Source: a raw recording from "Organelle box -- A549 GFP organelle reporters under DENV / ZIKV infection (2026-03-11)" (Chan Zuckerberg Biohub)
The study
Live A549 human lung adenocarcinoma cells, each well carrying one GFP-tagged organelle marker, were imaged in 3D every 6 hours on a spinning-disk confocal, as two uninfected wells, a Dengue-infected well and a Zika-infected well.

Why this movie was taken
It is one of 9 fields from Zika well D3 with the PNPLA2 marker, part of a systematic collection and not chosen for what it shows; companion fields cover Dengue (C3) and uninfected controls (A3, B3). Left panel: GFP-tagged PNPLA2, a marker for lipid droplets, as a maximum projection that may not span the whole cell depth, gamma 0.7, fixed contrast, brightest parts may saturate. Right panel: label-free phase of the same field, one plane. No channel reports which cells are infected. Four frames at 0, 6, 12 and 18 h after the first frame; filming began a few hours after virus was added, exact delay and dose not given. 0.353 µm per pixel. Cells can move, divide or detach unseen between frames; bleaching, drift and focus are not corrected. Fields of one well may overlap and are not independent replicates.

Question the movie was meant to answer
Do the distribution and brightness of the PNPLA2 signal, and the number, shape and appearance of the cells, change over 18 h in a Zika-exposed well, and if so how?

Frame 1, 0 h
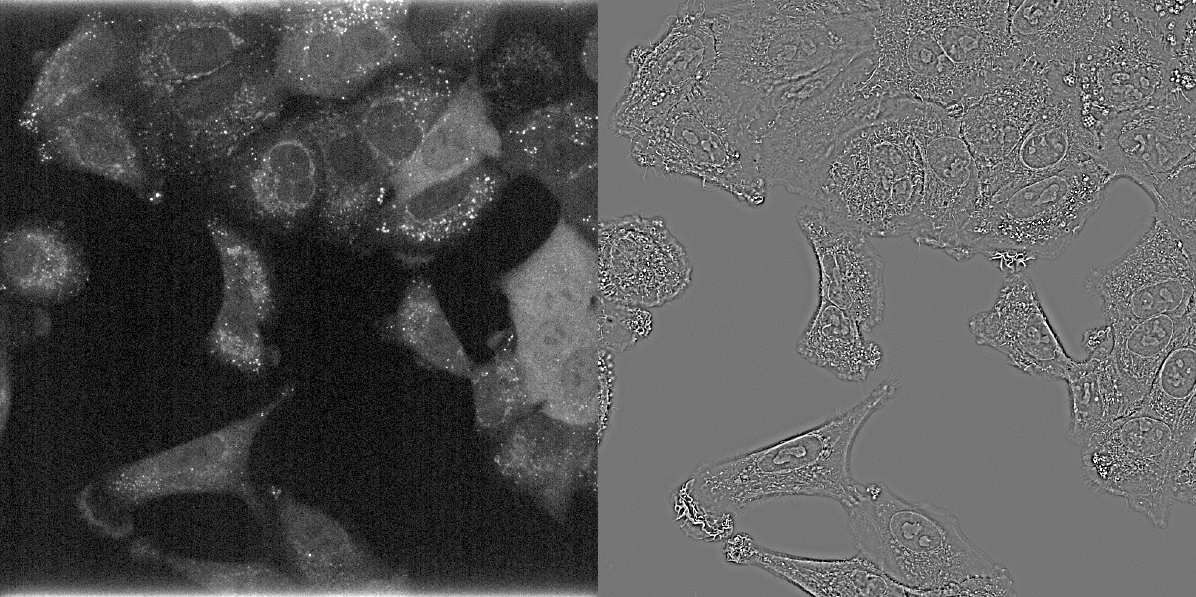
These A549 lung epithelial cells carry GFP-tagged PNPLA2 (adipose triglyceride lipase), which cuts the first fatty acid from triglyceride stored in lipid droplets. Droplets form from the ER, and in other cells the lipase reaches them from ER and cytosolic pools, with ABHD5 activating it and G0S2 restraining it. The freed fatty acids feed mitochondria and membrane synthesis. Zika replicates on remodelled ER membranes, and flaviviruses have been reported both to consume and to accumulate droplets depending on cell type, so the experiment asks whether the PNPLA2 pattern and cell health shift over 18 h.

At this starting point most cells look viable: they are flat and adherent, with smooth nuclei and clear nucleoli, packed into an epithelial sheet with open substrate beside it. PNPLA2 is divided differently from cell to cell. Many cells hold it in bright puncta, probably droplets, clustered around the nucleus or toward the periphery; a few also show a rim around the nucleus, consistent with an ER pool. The bright group at the sheet's edge carries mostly diffuse protein, including over its nuclei, perhaps because expression exceeds available droplet surface. One isolated cell is compact and granular. Infection status is unknown, so none of this variation can yet be assigned to Zika.

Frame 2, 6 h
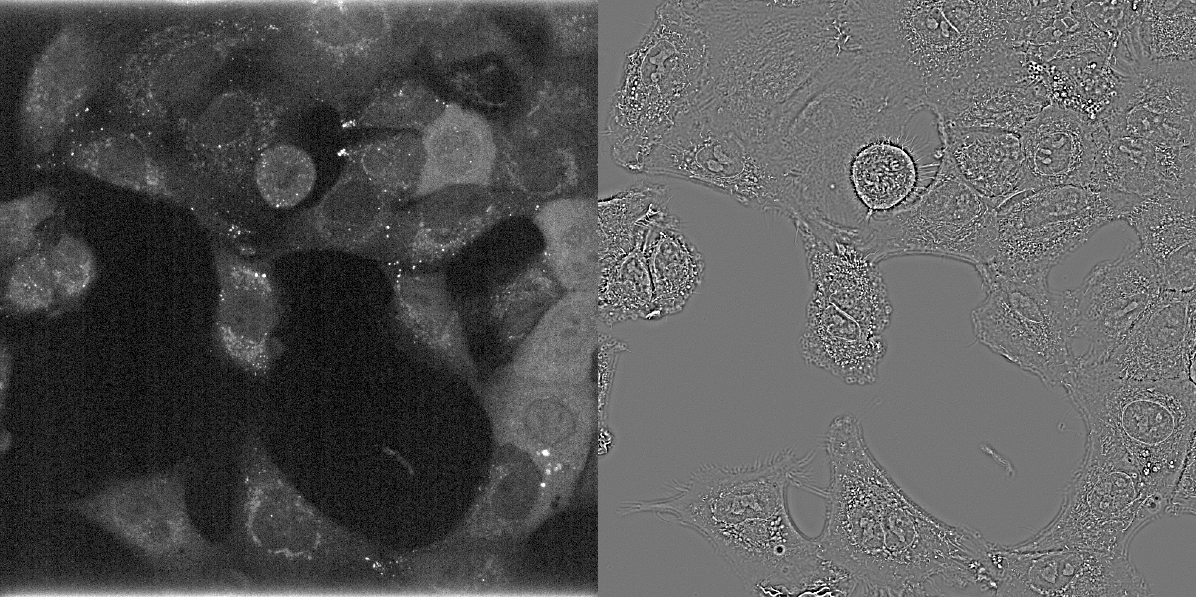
The sheet is still healthy and motile, and its cells are remodelling their droplet pool as they move. Cells have spread and joined into a continuous arc around the open substrate, and a lower cell trails retraction fibres where its margin withdrew. One cell in the sheet has rounded up, still tethered by fibres, most likely for mitosis, though early detachment is possible. The compact isolated cell's position now holds closely apposed cells separated by a cleft, suggesting division or a neighbour joining it.

PNPLA2 puncta have thinned in many cells, most clearly in the droplet-rich cell at the sheet's lower edge, while a few larger puncta stand out in the lower-right group. Lipolysis may be consuming small droplets while others enlarge or cluster, but spreading, focus or bleaching could also lower the count. The strongly diffuse cells remain diffuse, arguing against wholesale loss of the protein. None of this is specific to Zika, and no widespread death is visible.

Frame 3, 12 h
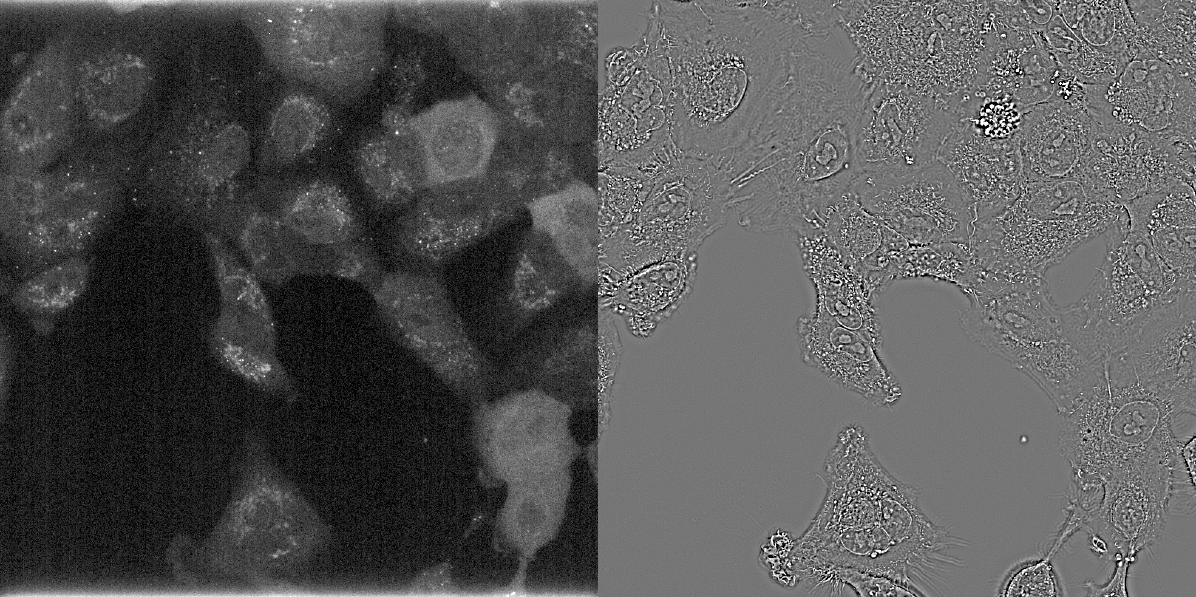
In the lower cell a rounded, finely granular body about 15 by 10 µm now lies beside the nuclei, which curve around it; no such body was distinct there at 6 h. A cell near the sheet's outer margin has a lobed nucleus bent around a similar mass. In other cells, Zika gathers ER into perinuclear replication compartments of 50–300 µm² (PMC10754076), so this is the first virus-compatible sign here, but crowded Golgi and lysosomes could look alike and nothing marks viral protein.

PNPLA2 also draws in: many puncta form a cap or crescent at the nucleus, and the share of bright puncta more than 15 µm from the nearest nuclear centre falls from about 28% to 20%. Their density drops slightly further, so inward transport or new perinuclear droplets have not restored what was lost. Strongly diffuse cells stay diffuse.

The rounded cell is gone. Two small cells with perinuclear puncta near its place could be its daughters, though the division was not caught; a dimmer one beside them is probably a flat cell already present at 6 h. The lower arc has broken, the lower cell stands apart with retraction fibres, and the lower-right diffuse cells have contracted. The cell to its left has left its position. A granular ball, perhaps a dying cell, lies beside a granule-filled, PNPLA2-poor cell.

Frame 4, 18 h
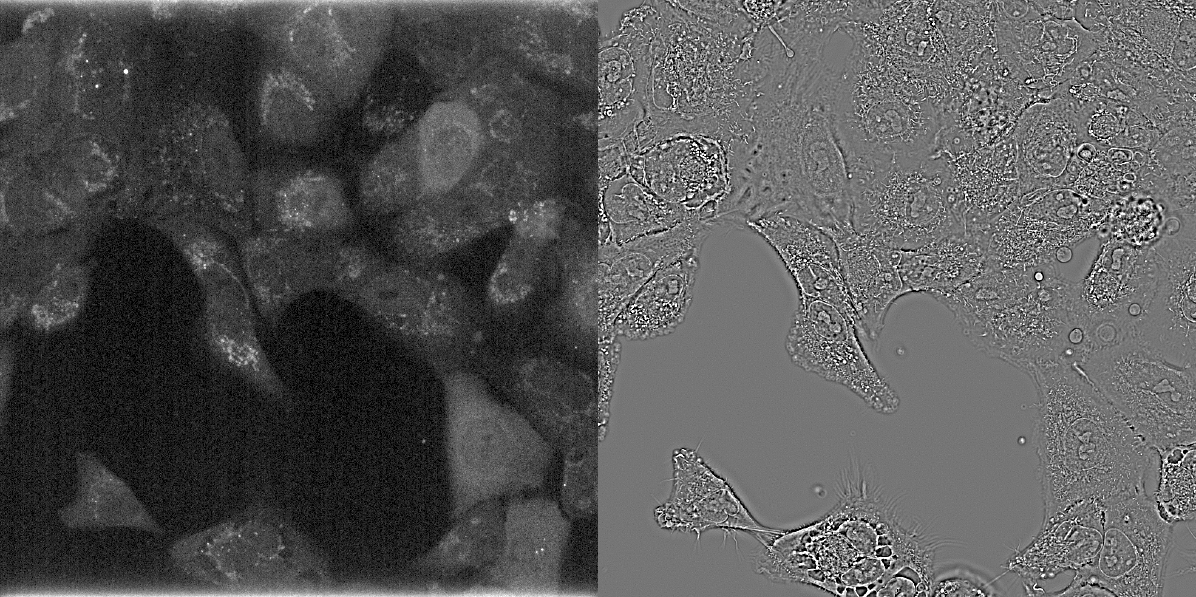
Some cells are now filling with large, clear vacuoles. In the lower cell, smooth-walled compartments ring the nuclei and the granular body between them, which is still there and now about 15 µm across; a cell at the right margin has similar clear spaces near its edge, and a cell touching the lower one holds a clear crescent. PNPLA2 in the lower cell lies in thin strands and puncta around the nuclei and granular body, as if vacuoles had displaced the surrounding cytoplasm or ER. In other cells, Zika infection has produced extensive ER-derived vacuoles (PMC6971992), so vacuolation following a perinuclear body is the most virus-compatible sequence so far, but endolysosomal swelling or other stress could also cause it, and no marker identifies infected cells.

Other cells remain adherent and keep perinuclear PNPLA2 puncta, but bright puncta are now only about a third as dense as at 0 h. The contracted diffuse cells have re-spread, making the 12 h contraction reversible remodelling rather than early death. The compact granular ball in the sheet has given way to a blurred granular patch at the same place, so it may have flattened or moved out of focus. A new granular ball with bright puncta and smooth, round blebs scattered around it sits near where a strongly diffuse cell lay, probably a dying cell, perhaps that one. A small cell now attaches to the vacuolated one; its origin was not captured.

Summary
These A549 cells store fatty acids as triglyceride in lipid droplets. PNPLA2 begins releasing them for membranes and fuel, so its puncta probably mark lipase on droplets, while diffuse signal suggests protein not bound to them. At 0 h many cells held bright puncta, often peripheral, and a few cells were strongly diffuse. By 6 h the puncta had thinned while the sheet spread and one cell rounded up. By 12 h that cell was gone, with two small cells near its place that could be its daughters. The remaining PNPLA2 puncta favoured one side of the nucleus, so droplets moved inward or peripheral ones were preferentially lost. Also by 12 h the lower cell had gained a granular perinuclear body that bent its nuclei. Between 12 and 18 h that cell filled with large clear vacuoles, and a cell at the right margin also appeared vacuolated. Granular bodies and blebs suggest isolated deaths, but most cells stayed adherent.

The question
The movie answers this partly. Bright puncta fall from about 18 to 6 per 1000 µm² of cell over 18 h, and the share lying more than 15 µm from a nuclear centre falls from about 35% to 20% at 12 h and 26% at 18 h. In one field from each uninfected well, bright puncta drop by about a quarter to a third in the first 6 h, then hold steady and often stay peripheral; in two other Zika fields they fall by about 60–80% by 18 h, and in one Dengue field by a similar amount. Bleaching alone is therefore an unlikely cause, though focus, projection depth and well differences remain. Strongly diffuse cells persist. Cell shape changes through spreading, contraction and re-spreading, and clear vacuoles appear in a small minority at 18 h; neither uninfected field examined shows comparable vacuoles. Cell number does not collapse, with roughly 26 nuclei in view at 0 h and 31 at 18 h, although migration prevents a true count. The contrast fits an effect of virus, but with one well per virus and infected cells unmarked it does not prove that Zika is the cause.

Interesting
1. In the lower cell a granular perinuclear body precedes vacuolation. Zika and Dengue concentrate ER in perinuclear replication compartments, 50–300 µm² for Zika (PMC10754076), and Zika can produce ER-derived vacuoles (PMC6971992), so the order fits advancing infection. A similar body lies between the nuclei of a cell in another Zika field at 18 h, and none was evident in the uninfected fields. Confidence is moderate, because Golgi or endolysosomal crowding could look alike. NS3 or dsRNA staining with ER and LAMP1 markers, plus blinded counts in control wells, would test this.

2. Strongly diffuse cells persist alongside punctate ones. High expression may exceed droplet surface, or these cells may have few droplets. An uninfected well has such cells too, so this pattern does not need virus. At 18 h one such cell in the sheet is brightest over its nucleus; free GFP could enter the nucleus, but flattening of the surrounding cytoplasm could look similar. A neutral-lipid dye, a GFP immunoblot and single-plane imaging would help.

3. The loss of puncta has two parts. The first 6 h drop is partly shared by uninfected wells, so handling or medium may contribute; the later decline is not seen in them. The later part could reflect lipolysis, lipophagy, inward transport or PNPLA2 leaving droplets: in neural cells, Zika lowers the amount of this lipase while droplets accumulate (PMC9992922). Confidence is moderate. Frequent imaging with a lipid dye, a lipase inhibitor effective on human PNPLA2 or nocodazole, and mock-treated controls would separate these.

